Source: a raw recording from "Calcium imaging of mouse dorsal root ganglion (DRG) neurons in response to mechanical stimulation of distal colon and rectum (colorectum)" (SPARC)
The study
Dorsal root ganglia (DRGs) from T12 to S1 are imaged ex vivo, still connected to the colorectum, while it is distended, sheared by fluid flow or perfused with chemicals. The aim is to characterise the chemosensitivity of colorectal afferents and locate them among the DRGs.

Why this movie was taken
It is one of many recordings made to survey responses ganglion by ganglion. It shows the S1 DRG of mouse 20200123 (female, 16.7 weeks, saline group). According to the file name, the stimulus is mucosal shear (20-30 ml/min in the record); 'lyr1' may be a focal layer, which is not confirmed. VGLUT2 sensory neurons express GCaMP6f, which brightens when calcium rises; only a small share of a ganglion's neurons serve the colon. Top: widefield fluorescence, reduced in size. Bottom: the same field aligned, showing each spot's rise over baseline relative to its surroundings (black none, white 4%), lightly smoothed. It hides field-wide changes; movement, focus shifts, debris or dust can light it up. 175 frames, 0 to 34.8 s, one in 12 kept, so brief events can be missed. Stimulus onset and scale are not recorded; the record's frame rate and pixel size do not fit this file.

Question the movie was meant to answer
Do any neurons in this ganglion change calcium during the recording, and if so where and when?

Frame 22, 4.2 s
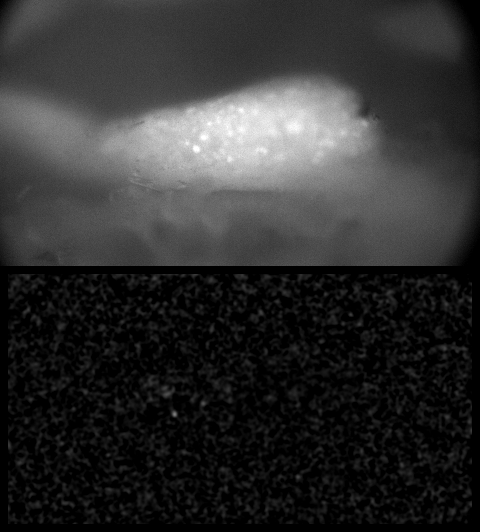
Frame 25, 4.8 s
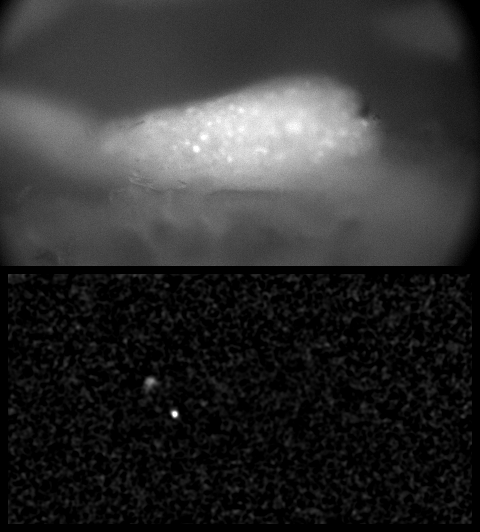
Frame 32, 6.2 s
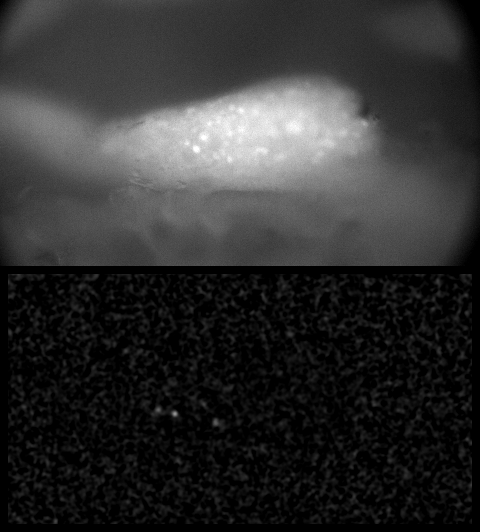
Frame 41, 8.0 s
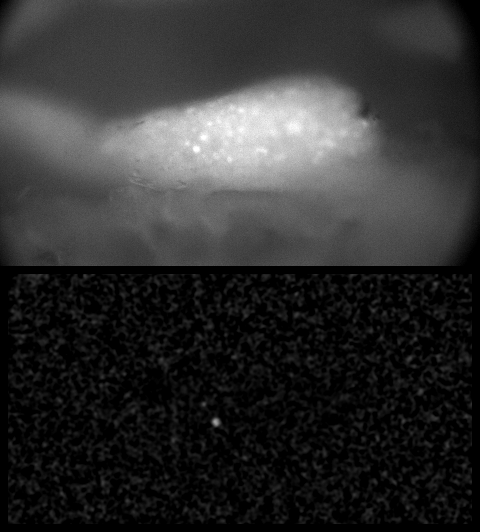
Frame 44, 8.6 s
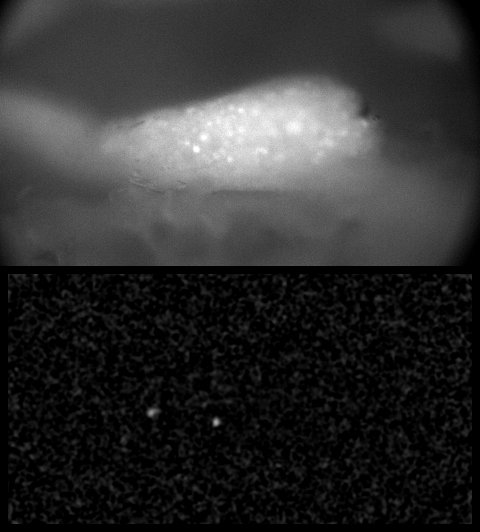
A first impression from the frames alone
One neuron fires just after both jolts, as an on-off afferent would. Frames: the ganglion jolts at about 4.0 s and back at about 26.0 s. This soma begins to rise at 4.2 s (to the 4% ceiling) and again at 26.2 s (to about 3.2%), the second time ending a lull of about 3 s. Its peak and decay do not follow the displacement, which persists after the second jolt. Known: rapidly adapting mechanoreceptors can fire at both the start and the end of a stimulus. Inference: if the jolts mark flow starting and stopping, this may be an S1 colorectal afferent that signals change in flow. The same cell also rises after a jolt in another shear recording and with distension steps. Caution: it bursts about a dozen times here, so one coincidence with a jolt is not rare.

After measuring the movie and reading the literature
Gut nerve cell: flow-onset response, offset unproven
One nerve cell in a mouse S1 ganglion brightened just after the first tissue jolt in both flow recordings, but after a late jolt in only one of them and amid many similar bursts, so a cell that signals both start and stop of flow is not shown.

The tests this claim needs most, a logged flow signal, full-rate timing and a no-flow control, cannot be run here. Of those that can, the offset test came out against it: a late-jolt response in 1 of 2 shear runs and after 2 of 12 pressure releases.

Pelvic sensory neurons report stretch of the colorectum and flow across its lining. The first reader proposed that one S1 neuron fires when flow starts and again when it stops. The cell is a compact soma at panel (148,175). The ganglion shifts slightly at 4.0 s and 26.0 s. At the first shift the cell climbs to about 10% by 5.0 s, far above all 88 other bright spots, with focus unchanged. The rise repeats in the second shear run (+2.4%, above all 77 spots), so the early response stands in 2 of 2 runs.

At 26.2 s the cell brightens again, mainly at 26.8-27.2 s. This is real, soma-specific calcium. But the cell makes 17 separable peaks in 35 s, and bursts of similar size occur at 29.4, 32.6 and 33.6 s without a shift. About 30% of arbitrary times lie as close to a burst onset, and 9% have as large a rise. The reported 3 s lull is wrong: a burst at 24.6 s leaves about 0.8 s of quiet. In the other shear run nothing follows the late jolt at 28.0 s (+0.25%) or a possible jolt at 15.0 s. That null has moderate power, because responses there are weaker.

In three distension-like movies the cell rises above every control spot after 6 of 12 onsets and 2 of 12 releases, and falls after 5 releases. No single movie's onset locking passes a 5% shift test, so part of this may be ongoing bursting. One of these movies is labelled shear but looks like stepped distension.

The best account is a mechanosensitive neuron, probably colorectal, that responds near stimulus onset and bursts irregularly. Seen: the rises and their counts. Inferred: that jolts mark valves, and that shear or pressure is the cause. The raw images show both rises, so display processing did not make them, but keeping one frame in 12 limits timing.

The group's papers already define afferents responding to shear and distension. The nearest, PMC6513768, found none of the dual class in S1. One cell in one mouse, without clear responses at every pressure, does not overturn that. Interest is low.

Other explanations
(1) True on-off or flow-change afferent, about 12%. For: rises after both jolts here. Against: late-jolt response 1 of 2 shear runs, 2 of 12 pressure releases, falls after 5 of 12, equal bursts without jolts.
(2) Rebound or state change after flow stops, about 13%. For: mean raw activity 3.1% after 26.2 s, 1.5% at 17.4-26 s, 0.1% at 12-17.4 s. Against: bursting resumed by 17.4 s; in lyr0_3 0.32% after against 0.43% before.
(3) Bursting wholly unrelated to the stimulus, about 7%. For: irregular bursts and weak shift-test results. Against: the early-jolt rise is the largest event in both shear runs (1.2% and 1.8% of frames).
(4) Motion, focus or dust artefact, about 3%. Against: controls and focus flat in the shear runs, no ring. It is less well excluded in lyr0_2, where shifts reach 1.4 px.
Not separable from the main account: a pressure transient at flow start, suggested by the overshoot in displacement at 4.6 s.

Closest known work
NEAREST: PMC6513768 (opened, passages): same type of ex vivo preparation, stimuli and DRG GCaMP6f, 791 afferents in four classes. Same: responses to shear and distension. Different: muscular-mucosal afferents reported absent from S1; no on-off cell in the passages read. Left as new: at most one S1 cell with activity in both kinds of run.
PMC7991386 (opened, passages): same system; classifies dual responders and pools L5-S1 for class proportions; no off response found.
PMC6288476 (opened, review passages): mouse pelvic muscular/mucosal afferents known; rapidly adapting distension firing noted for splanchnic mesenteric afferents.
PMC3791392 (opened, passages): stretch-evoked calcium in mouse colonic afferent endings; no flow or off response in the passages.
PMC8578905 (not opened, search abstract only): rat urethral afferents respond to flow and pressure.

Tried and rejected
Motion/focus artefact in the shear runs: rejected with 88 and 77 control spots and a focus measure. Off response: tested at late jolts (1 of 2) and 12 releases (2 of 12); not supported. Shared response of active cells to the late jolt: none of the other six rises by more than 0.32% in the main run. My earlier count of 9 of 12 step onsets used a panel threshold without controls; with control spots it is 6 of 12. PROCESSING: the raw top panel, realigned by me, shows both rises, so the display panel's background subtraction and smoothing did not create them; smoothing may move panel onsets by a frame or so. Keeping one frame in 12 could hide brief bursts, alias timing and make the second onset look more tightly linked. Widefield light from out-of-focus cells could contribute. Literature searches for colorectal on-off or flow-offset afferents found no match in their listed results.

